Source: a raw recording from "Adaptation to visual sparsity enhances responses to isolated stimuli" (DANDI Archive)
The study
The authors image genetically targeted neurons of the optic lobe by two-photon microscopy in living, head-fixed flies viewing light and dark patterns, and ask whether and how responses depend on stimulus sparsity (contrast changes rare and isolated, or dense). The optic lobe is built of repeating columns serving neighbouring points of the visual field.

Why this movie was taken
It is one of many recordings across cell types, not chosen for what it shows; it may be uneventful. Mi1 neurons (ON-pathway medulla cells; female, R19F01 driving UAS-GCaMP6f) express a calcium sensor, brighter with more calcium. Top: fluorescence. Bottom: difference from each pixel's median in this clip (grey none, white brighter, black dimmer). One plane, one minute starting 0.5 min into 8 min; 195 frames, each averaging 4 raw frames, about 0.31 s apart at the stated 13 frames/s (the file also lists 3). Stimuli and their times are not recorded; scale unknown. Background subtracted, smoothed, enlarged 2x; alignment jumps undone in 6 raw frames. Remaining whole-image jumps are not neural activity; paired black and white edges may be tissue motion, speckle is photon noise, faint stripes stray stimulus light. Bleaching is not corrected; orientation may be rotated or mirrored.

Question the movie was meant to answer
Does Mi1 calcium change during visual stimulation, and where and when?

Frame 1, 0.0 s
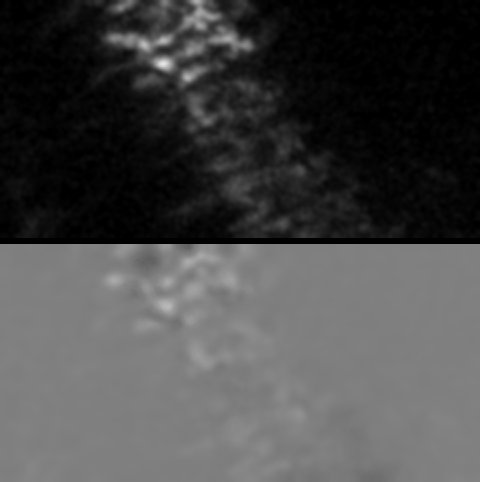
Mi1 neurons carry brightness-increment (ON) signals through the medulla, one cell per column. From other work, light increments quiet L1 in the lamina; L1's glutamate inhibits Mi1 through GluClα chloride channels, so releasing that brake depolarizes Mi1, although GABA receptors also shape the ON response and Mi1 keeps responding when it alone loses GluClα (PMC6845231). Calcium then enters its arbors, and it excites T4 motion-detecting dendrites, probably through acetylcholine (PMC5435463). Each Mi1 branches in several medulla layers, near M1, M5 and M9-10, so calcium in a patch of arbor reports contrast at one point in visual space. The recording probes whether these columns respond locally and briefly, or together, while the fly watches patterns.

At the start, GCaMP6f marks an oblique band of knotted arbors, probably neighbouring columns cut within one or more layers; the layer cannot be named from this plane. Arbors at one end are far brighter than the rest of the band, which may reflect higher calcium, stronger sensor expression or better focus. A fine process leaving this group may be a neurite. Several bright arbors also exceed their own median, with a weaker excess along the dimmer band, fitting raised calcium. But dark patches lie between them, so a small tissue shift could contribute, as could signal not yet bleached. A single frame cannot show a visual response.

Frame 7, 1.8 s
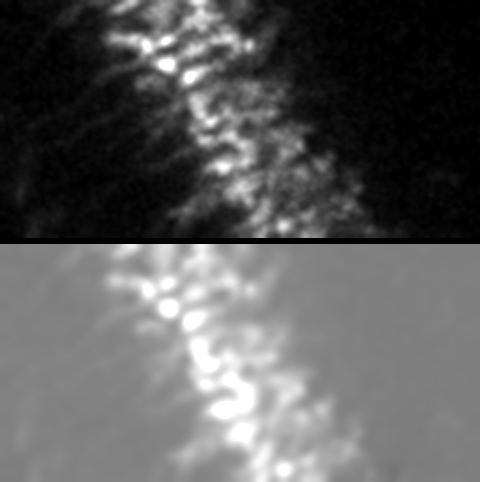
Mi1 calcium rises steeply along the whole visible band, as expected if many columns depolarize almost together. The arbors hold nearly steady until 1.2 s. The already bright group then climbs by 1.5 s, with only a weak rise in its neighbours, and by 1.8 s the formerly dim columns brighten strongly. The excess over the median now fills the arbors without matching dark edges, and the surrounding neuropil stays dark, so calcium entry explains it better than tissue motion or stray light.

Fine, roughly parallel processes on one flank also brighten from 1.5 s; they are probably the column-wise neurites linking Mi1's layers, although a slight focus change could help reveal them. A wide light increment relieving L1's inhibition of many Mi1 cells would fit, and the lag along the band could reflect a moving edge, but stimulus timing is unknown.

The excess seen at the start barely changed for 1.2 s, with its dark patches, so a small tissue offset now seems likelier there than a calcium response.

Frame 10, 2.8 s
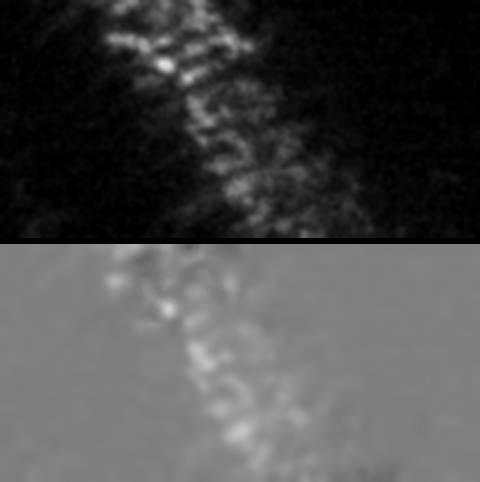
Mi1 calcium falls back along the band, making the rise a brief transient. Most arbors have lost much of their excess by 2.2 s and fade more gradually to 2.8 s, when a weak excess remains, mainly along the flank bearing the fine processes. Calcium entry has probably dropped as the cells repolarize, with pumps and exchangers clearing the ions. In other work Mi1 calcium peaks at light onset and decays within about 2 s to a lower plateau while the light stays on (PMC6845231), so an adapting response, the end of an ON stimulus, or a dark edge restoring L1's glutamatergic inhibition could each fit. GCaMP6f's own decay slows the visible fall.

The columns do not decline in unison: those at the far end of the formerly dim stretch hold or rise slightly to 2.2 s while the others fall, then drop too. With the earlier lag, this modestly supports activity sweeping along neighbouring columns, perhaps driven by a moving edge. The fine processes fade with the arbors, consistent with shared calcium, though a passing focus change is not excluded.

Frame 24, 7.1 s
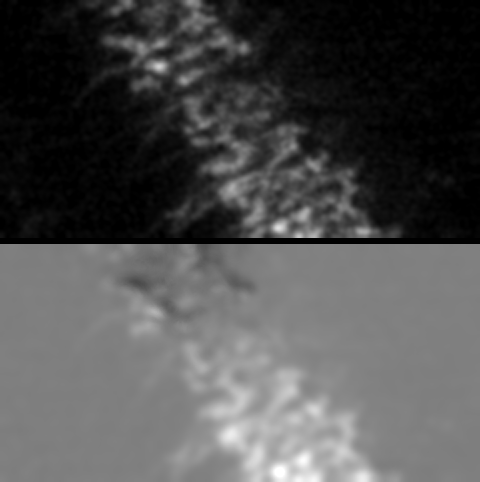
Mi1 columns at the far end of the formerly dim stretch now fire a strong calcium transient of their own, while the originally bright group stays out of it. The whole band is near its median at 6.5 s; by 7.1 s these arbors brighten steeply, with the rise weakening toward the bright group and the neurites on their flank brightening too. The same arbors were visible but dim at 6.5 s, so calcium entry explains this better than refocusing. The bright group's mixed dark and light edges suggest a slight tissue shift.

Earlier the balance was reversed: the bright group rose again at 3.4 s while the other columns faded. A smaller far-end rise at 5.5 s is less certain, because it follows smearing at 4.9 s that is probably movement, not activity. Columns can therefore respond separately, as expected if ON contrast relieves L1 inhibition only in part of the visual field, though stimulus timing is unknown.

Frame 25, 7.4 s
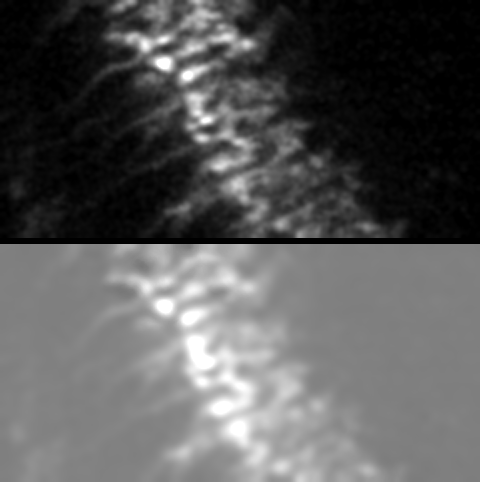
Mi1 calcium activity now passes to the neighbouring columns: the middle stretch and the originally bright group, silent 0.3 s ago, brighten steeply, while the far-end arbors lose much of their excess but stay above their median. Rise in one set of columns during fall in the next is what a moving ON edge would produce, relieving L1's inhibition of Mi1 column by column. The order is opposite to the lag seen at 1.5–1.8 s, so an edge travelling the other way is possible, as are separate local flashes; stimulus timing is unknown.

The excess is strongest along the flank where the neurites enter, and several of these processes brighten too, consistent with calcium rising throughout each cell. The arbors have shifted slightly and the neurites look sharper, so a focus change may exaggerate this flank and the far-end drop. It is unlikely to explain the broad gain in the bright group, whose arbors were already visible at 7.1 s and now brighten largely without matching dark edges.

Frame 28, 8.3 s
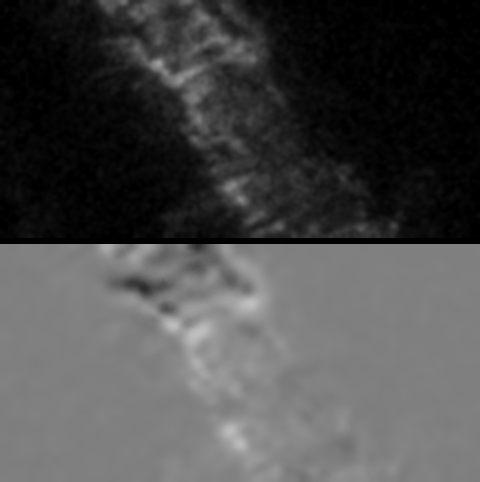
Mi1 calcium drops back across the band in roughly the order it rose, although tissue movement blurs the detail. The far end, first to respond, keeps only about a third of its peak excess at 7.7 s and is almost at rest by 8.3 s. The middle columns keep about half at 7.7 s, while the bright group, last to join, still holds most of its own before falling quickly by 8.0 s. A passing ON edge would release columns in that order, so this modestly supports the handover at 7.4 s. Mi1 probably repolarizes as its response adapts or L1's inhibition returns, and pumps and exchangers then clear calcium; a weaker remainder along the middle columns' neurite flank thins to scattered patches at 8.3 s.

The flank neurites fade over about 0.9 s, much as they did after the 1.8 s transient, as calcium shared with the arbors would predict. The visible arbor pattern then changes, and dark and light edges interlock in the bright group from 8.0 s, so the brain probably shifted and some cells left focus. Dark patches there are not good evidence of calcium below baseline.

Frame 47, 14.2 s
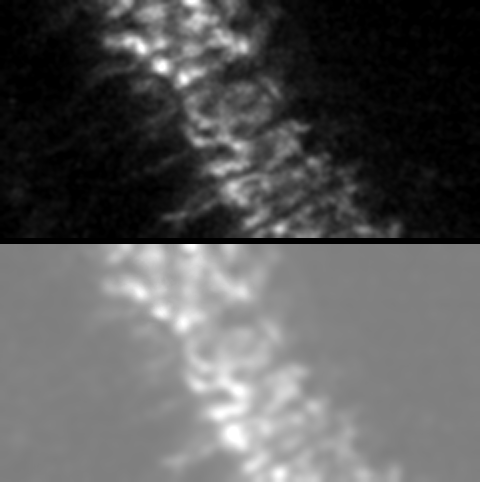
Mi1 columns along the whole visible band share a strong calcium transient after about five quieter seconds, and the bright group leads it. That group begins to rise at 13.5 s and is near its peak by 13.8 s, with the flank neurites already bright, while the far end has barely moved. By 14.2 s the ring-like middle arbors and the far end have risen too, with almost no matching dark edges. The lag along the band is nearly 0.5 s, and the arbors keep their positions, so calcium entry explains the rise better than refocusing. The order repeats that at 1.5–1.8 s, about 12.3 s earlier, as an ON edge releasing columns from L1's inhibition one after another could produce; stimulus timing is unknown. A weak excess in part of the far stretch at 13.2 s precedes this and does not lead the main rise.

Before this, the middle columns' remainder persists weakly at 9.2 s and largely fades by 10.2 s, as slow calcium clearance and sensor decay would produce. The interlocking pattern of 8.3 s vanishes, then recurs at 11.1 s, supporting tissue movement, probably the brain shifting repeatedly between similar positions.

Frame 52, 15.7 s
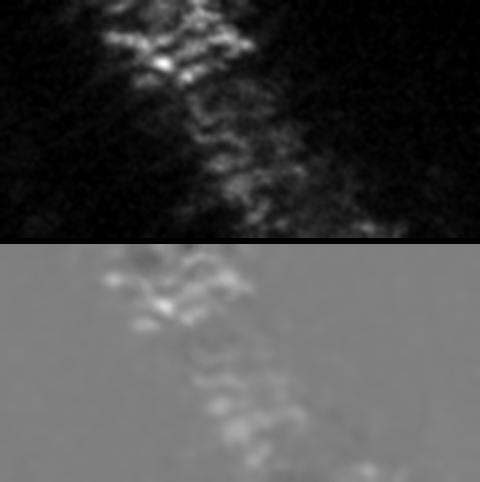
Mi1 calcium declines along the whole band, so this shared response is again a transient. A large part of the excess is gone within about 0.6 s, and the rest fades more slowly to 15.7 s. That shape fits cells repolarizing as the response adapts or L1's inhibition returns, with calcium clearance and GCaMP6f's own decay probably stretching the tail. Although the bright group led the rise, no columns rise as others fall, and the decline is close to simultaneous, so it adds nothing to the case for a sweep.

A dip at 14.8 s and partial recovery at 15.1 s occur in the bright group, the middle columns and the flank neurites alike. The arbors look blurred at 14.8 s and sharp again at 15.1 s, so movement or refocusing explains this better than a second calcium rise, and the fall by 14.8 s is exaggerated.

Columns differ in what remains: the ring-like arbors and most of the far end are almost back at their medians, while the middle columns beside the neurite flank keep a weak excess. The bright group's persistent excess now alternates with dark patches, making displaced arbors likely to contribute alongside any residual calcium.

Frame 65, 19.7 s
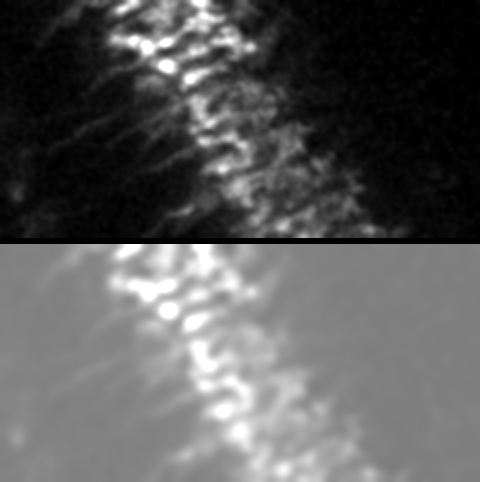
Mi1 columns first respond locally, then along the whole band. Residual calcium drains until the non-bright columns are near their medians at 17.8 s. By 18.5 s a small set of middle columns brightens alone, on the neurite flank and more weakly across the band. These two patches line up roughly along the neurites' direction, so they are probably arbors of the same one or few columns at different depths. Such a local rise fits ON contrast releasing only those cells from L1 inhibition.

The patch persists at 19.1 s as the far end begins to rise. The far-end columns then climb steeply and peak at 19.4 s, while the bright group is only starting; by 19.7 s the middle columns and the bright group peak, with almost no matching dark edges, as the far end already declines. Calcium therefore passes from the far end toward the bright group, as at 7.1–7.4 s about 12.3 s earlier and opposite to the order at 13.5–14.2 s. An ON edge entering from the far end would fit. The rise does not spread outward from the 18.5 s columns.

The bright group's mixed light and dark pattern outlasts the other columns' decay, supporting displaced arbors there rather than lingering calcium.

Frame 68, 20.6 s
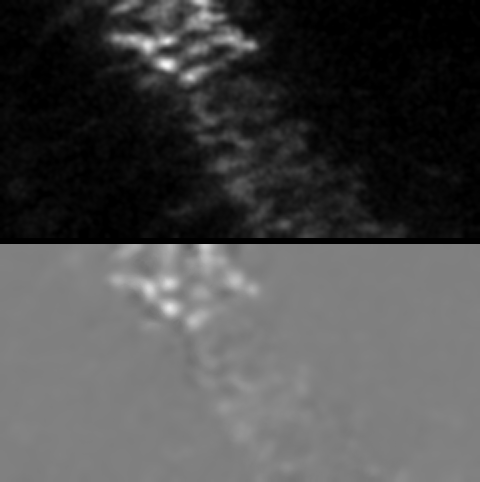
Mi1 calcium falls along the whole band, ending the transient, and the columns that rose first drain first. By 20.0 s the far end keeps about a third of its peak excess, the middle columns about half and the bright group about two thirds. The remainder fades more slowly to 20.6 s, when the middle, ring-like and far-end columns are only slightly above their medians. That graded fall extends the rise from far end to bright group and favours an ON edge passing along the columns over one common flash. With no plateau after each peak, calcium entry probably stopped or fell sharply soon afterward, as expected if Mi1 adapts or L1's inhibition returns; calcium clearance and GCaMP6f's own decay would then shape the tail.

The flank neurites dim with the arbors and nearly disappear.

The bright group keeps the largest excess. Its late rise explains part of that, and its higher fluorescence enlarges any absolute difference, but dark patches emerge between its arbors by 20.3 s. Displaced arbors therefore probably add to residual calcium there.

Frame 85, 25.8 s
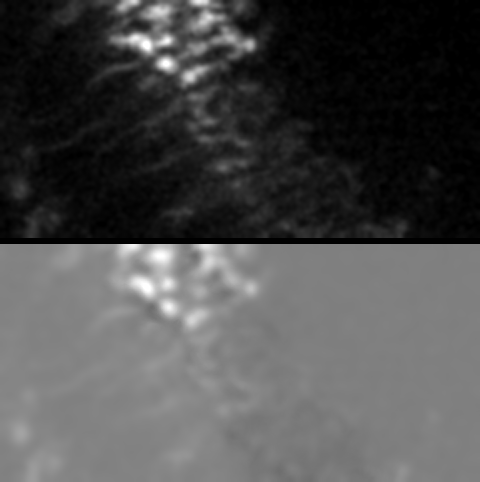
Mi1 calcium finishes draining from the last transient, then rises sharply in the bright group. By 21.5 s the bright group has lost most of its excess with its arbors still in place, so residual calcium explains much of what remained at 20.6 s. By 22.5 s the other columns are near their medians, as clearance and sensor decay would produce.

Brain movement intervenes. A weak far-end rise at 23.4 s comes amid smearing, the whole band shifts at 24.0 s, and a far-edge excess at 24.6 s follows directly on that shift, so none of these is secure as a response.

At 25.8 s the bright group is far above its median, with few dark edges, while the far end is slightly below. The flank neurites and faint patches beyond them, perhaps arbors in another layer, brighten at the same moment. The same combination marked the start of the 1.5 s rise, and the neurites also brightened as the bright group led at 13.8 s, about 12 s ago. Calcium entry beginning in these columns is therefore the better reading, as an ON edge reaching them first would produce. A small change of focal plane may still add to the gain and lower the far end.

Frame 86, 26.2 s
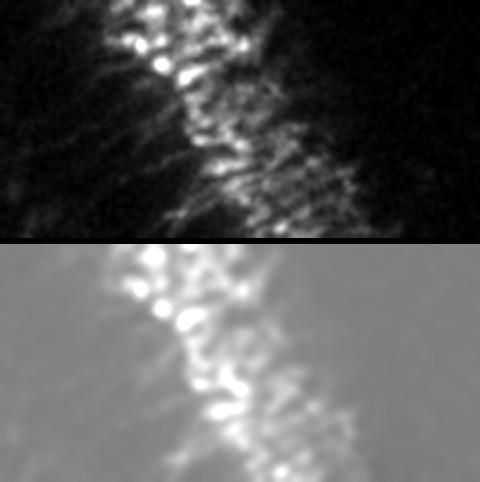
Mi1 calcium now rises along the whole visible band, so the bright group's gain at 25.8 s was the start of a shared response rather than one confined to those columns. Within about 0.3 s the middle, ring-like and far-end arbors climb well above their medians, strongest along the neurite flank, while the bright group gains further and almost no dark edges appear. The bright group leading repeats the order at 1.5–1.8 s and 13.5–14.2 s, at intervals of about 12 s. An ON edge entering from the bright group's end and releasing successive Mi1 cells from L1's inhibition would fit, although stimulus timing is unknown.

The faint patches beyond the neurites are already fading while the neurites hold, as they did straight after 1.5 s; calcium falling early in those arbors would do this, and a small focus change may contribute. The far-end arbors also sharpen, but simply returning to the usual plane should bring them back to about their medians, so the broad excess favours calcium entry.

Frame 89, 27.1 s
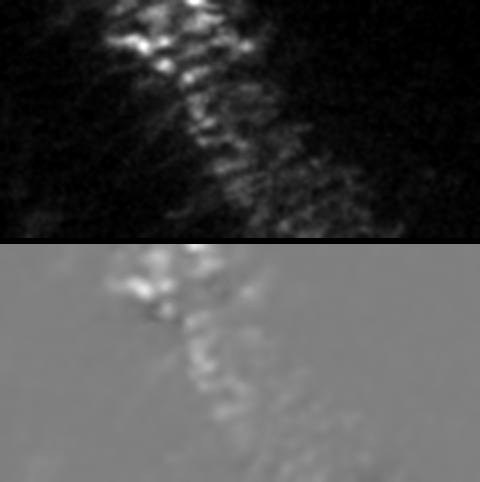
Mi1 calcium drains from the band, but not in unison: at 26.5 s the bright group and middle columns have already lost much of their excess, while far-end arbors hold theirs and some gain. The far end then falls sharply by 26.8 s and is almost at its median by 27.1 s. Rising late and falling late repeats the order at 1.5–2.2 s, so this strengthens the case that the far end's lag was real. An ON edge crossing from the bright group's end, releasing Mi1 from L1's inhibition column by column, would fit better than one simultaneous flash, although small shifts in position and focus continue.

A weak excess persists along the middle columns' neurite flank, as after earlier transients. These arbors also peaked highest, so a larger calcium load or brighter sensor could explain the longer tail without slower clearance. The neurites themselves fade with the arbors. In the bright group, dark patches from 26.5 s onward make displaced arbors a likely part of its remaining excess.

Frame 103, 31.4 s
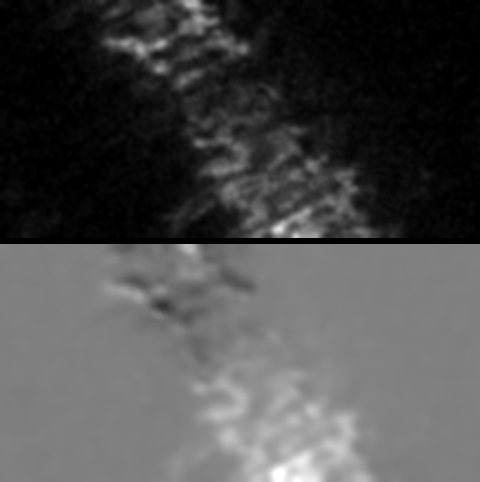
Mi1 columns at the far end fire a strong local calcium transient, while the bright group and the middle columns nearest it stay out. Near their medians at 30.8 s, the far-end arbors brighten steeply by 31.4 s, most at the edge of view and less toward the middle, and the fine processes beside them brighten too. A slight shift probably explains the bright group's paired light and dark edges, but not a broad gain in arbors already visible, so calcium entry is the better reading. The pattern repeats 7.1 s: ON contrast in part of the visual field would release only these cells from L1 inhibition, and an edge entering from this end is possible.

A smaller local response comes first. At 27.7 s the middle columns next to the bright group gain calcium on the neurite flank and, more weakly, across the ring-like arbors, then lose most of it by 28.6 s. Their 27.1 s remainder was therefore not simply a draining tail. A faint far-end rise at 29.8 s is uncertain because the tissue shifts.

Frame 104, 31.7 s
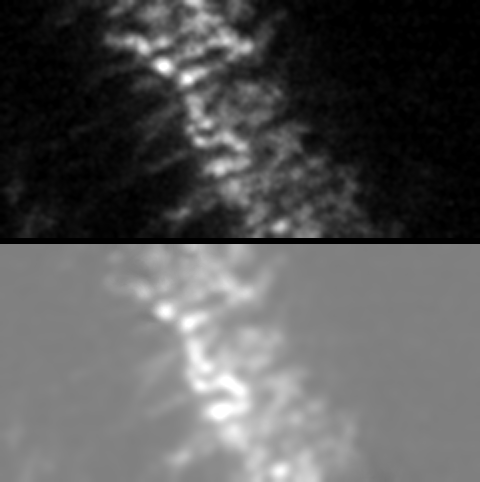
Mi1 activity passes from the far end into the middle columns and bright group, repeating the handovers at 7.1–7.4 and 19.4–19.7 s. Within 0.3 s these arbors brighten steeply, most along the neurite flank, with almost no matching dark edges, while the outermost far-end arbors lose much of their excess. The order fits an ON edge releasing successive columns from L1's inhibition, with a lag of about 0.4 s along the visible band.

The three handovers are about 12.2 s apart, and so are the rises led by the bright group at 1.5, 13.5 and 25.8 s. The two kinds alternate, with opposite order each time. Mi1 is therefore probably answering a repeating stimulus sequence, perhaps including edges that cross this part of the visual field one way and then the other, though its timing is unrecorded and separate local flashes could produce the same order.

The flank neurites brighten too, as shared calcium would predict. They also look sharper, so a focus change may exaggerate the flank's peak and the far-end drop.

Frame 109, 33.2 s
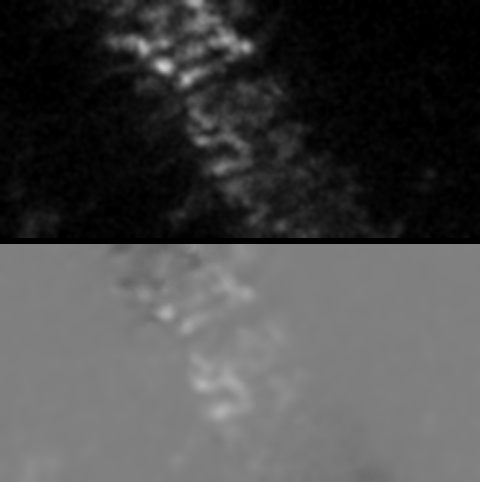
Mi1 calcium drains in roughly the order the columns rose, supporting a sweep toward the bright group. By 32.0 s the middle columns lose much of their excess and the far end falls further, while the bright group largely holds and its flank-side arbors gain. That group still stands out at 32.3 s, then drops by 32.6 s and is almost at its median by 32.9 s. As after the 7.4 and 19.7 s peaks, the late-joining columns briefly outlast the middle ones, as a passing ON edge would predict, although small shifts in position and focus could add to the gain.

The middle columns' neurite flank keeps a weak excess to 33.2 s. The arbors that keep it include the pair of patches that brightened alone at 18.5 s, so weak continued entry in those few columns is possible alongside residual calcium and GCaMP6f decay. The neurites themselves fade with the arbors. The bright group's slight recovery at 33.2 s comes with dark patches, so displaced arbors explain it better than new calcium entry.

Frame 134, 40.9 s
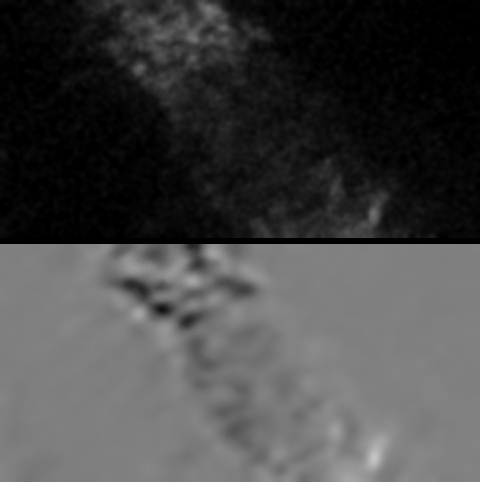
Mi1 columns along the whole band share a strong calcium transient around 38.5 s, and the bright group leads again. That group and the flank neurites climb at 38.2 s while the far end is only beginning; the middle and ring-like arbors peak with the bright group at 38.5 s, and the far end peaks last, at 38.8 s, as the others fall. Almost no dark edges accompany the rise. This is the order of 1.5, 13.5 and 25.8 s, again about 12.3 s after the previous one, so an ON edge crossing from the bright group's end and relieving L1's inhibition column by column fits.

Beforehand, interlocking edges from 34.5 to 35.4 s indicate a brain shift. The far-edge brightening at 35.7 s follows directly on it, as similar far-edge gains followed the shifts at 4.9, 11.1 and 24.0 s, so settling tissue explains it better than a local response. A bright-group gain at 36.9 s is uncertain for the same reason.

The shared excess is gone by 39.7 s, probably largely through calcium clearance. The band then smears and shifts, and by 40.9 s its knotted arbors have become fine-grained and dim. The plane has probably moved off them, so their dark imprints do not show calcium below baseline, and the bright far-end process may simply have come into view.

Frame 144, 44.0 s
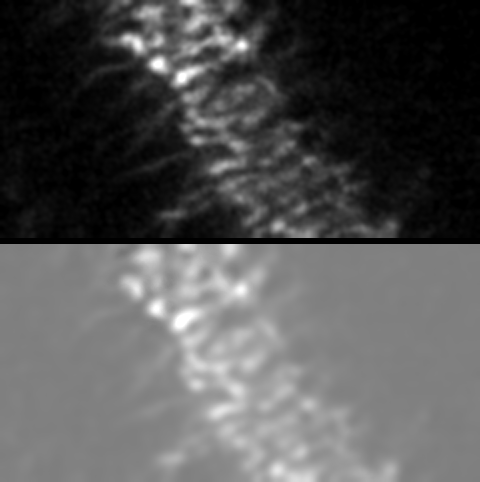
Mi1 columns produce another strong transient along the whole band, and this time the far end leads. Its arbors climb steeply by 43.7 s, when the bright group has gained only part of its rise and the middle columns less; by 44.0 s the ring-like and middle arbors and flank neurites are bright and the bright group is still climbing. The arbors stay close to their 43.4 s positions and almost no dark edges remain, so calcium entry explains it best. The order matches 7.1, 19.4 and 31.4 s, again about 12.3 s after the last of these, as an ON edge entering from the far end and relieving L1's inhibition column by column could produce.

The local middle-column response that preceded the 19.7 s peak is not seen at the matching times: those columns are at or slightly below their medians at 43.1 and 43.4 s. That local response therefore seems separate from the repeating sequence.

Before this, the knotted arbors return by 41.5 s, confirming the earlier focus loss. The bright group's excess then fades by 43.1 s while its arbors stay nearly in place, suggesting that calcium clears there, but persistent dark patches show displacement contributes too.

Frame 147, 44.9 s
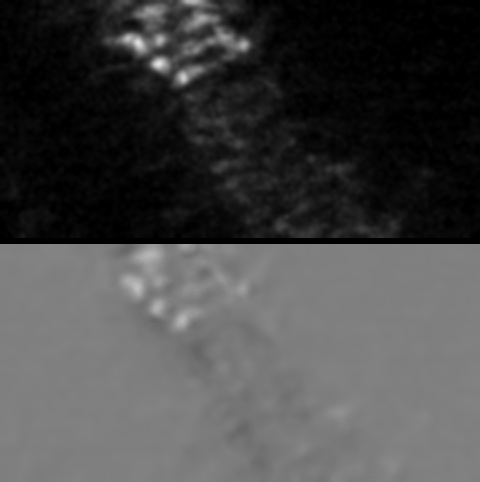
Mi1 calcium falls quickly from the peak, with the bright group last, as the far-to-bright order of the rise predicts. By 44.3 s the middle, ring-like and far-end columns have lost much of their excess, while the bright group reaches its own peak, most clearly in arbors on the neurite flank. That group declines from 44.6 s, when the others are close to their medians. It also outlasted the rest after 7.4, 19.7 and 31.7 s, so an ON edge reaching these columns late fits better than a shift of tissue onto them, although a dark rim beside them from 44.6 s shows some displacement. The flank neurites fade from 44.3 s.

By 44.9 s the middle columns dip just below their medians, yet they remain slightly above their level just before the response. Their resting fluorescence has fallen by roughly a quarter since the first half of the minute, so bleaching or slow focus drift, rather than L1's returning inhibition, best explains the low level. The remaining tail is smaller than after most earlier transients, which suggests that position and focus also shaped those tails.

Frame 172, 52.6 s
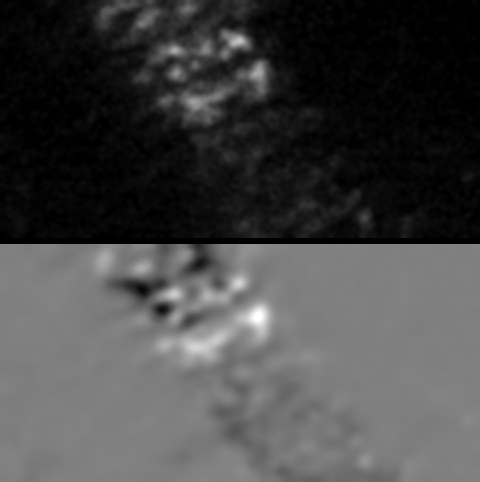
Mi1 columns produce another strong sweep at 50.5–51.1 s, led by the bright group. That group is quiet at 50.2 s, though the flank neurites have begun to brighten. By 50.5 s the bright group roughly doubles, with the ring-like and middle arbors and the neurites rising beside it while the far end is still dark; at 50.8 s the far end rises threefold as the bright group falls. The weak far-end excess at 51.4 s is this response's tail. The order repeats 1.5, 13.5, 25.8 and 38.2 s at intervals of about 12.2 s, as an ON edge relieving L1's inhibition from that end could produce.

Before it, the bright group's excess drops by 46.2 s, as clearing calcium would produce, while nearby middle columns gain slightly before fading by 47.4 s, a possible weak local response.

The tissue jumps by 48.6 s, returns by 50.2 s and jumps again by 52.6 s, so the bright group's interlocking edges mainly reflect displacement. Arbors bordering that group shine at 52.6 s, about half again as bright as in a closely matching displaced view at 34.8 s. A small local calcium response there is plausible, about 24.3 s after the one at 27.7–28.6 s, but a different depth could also explain it.

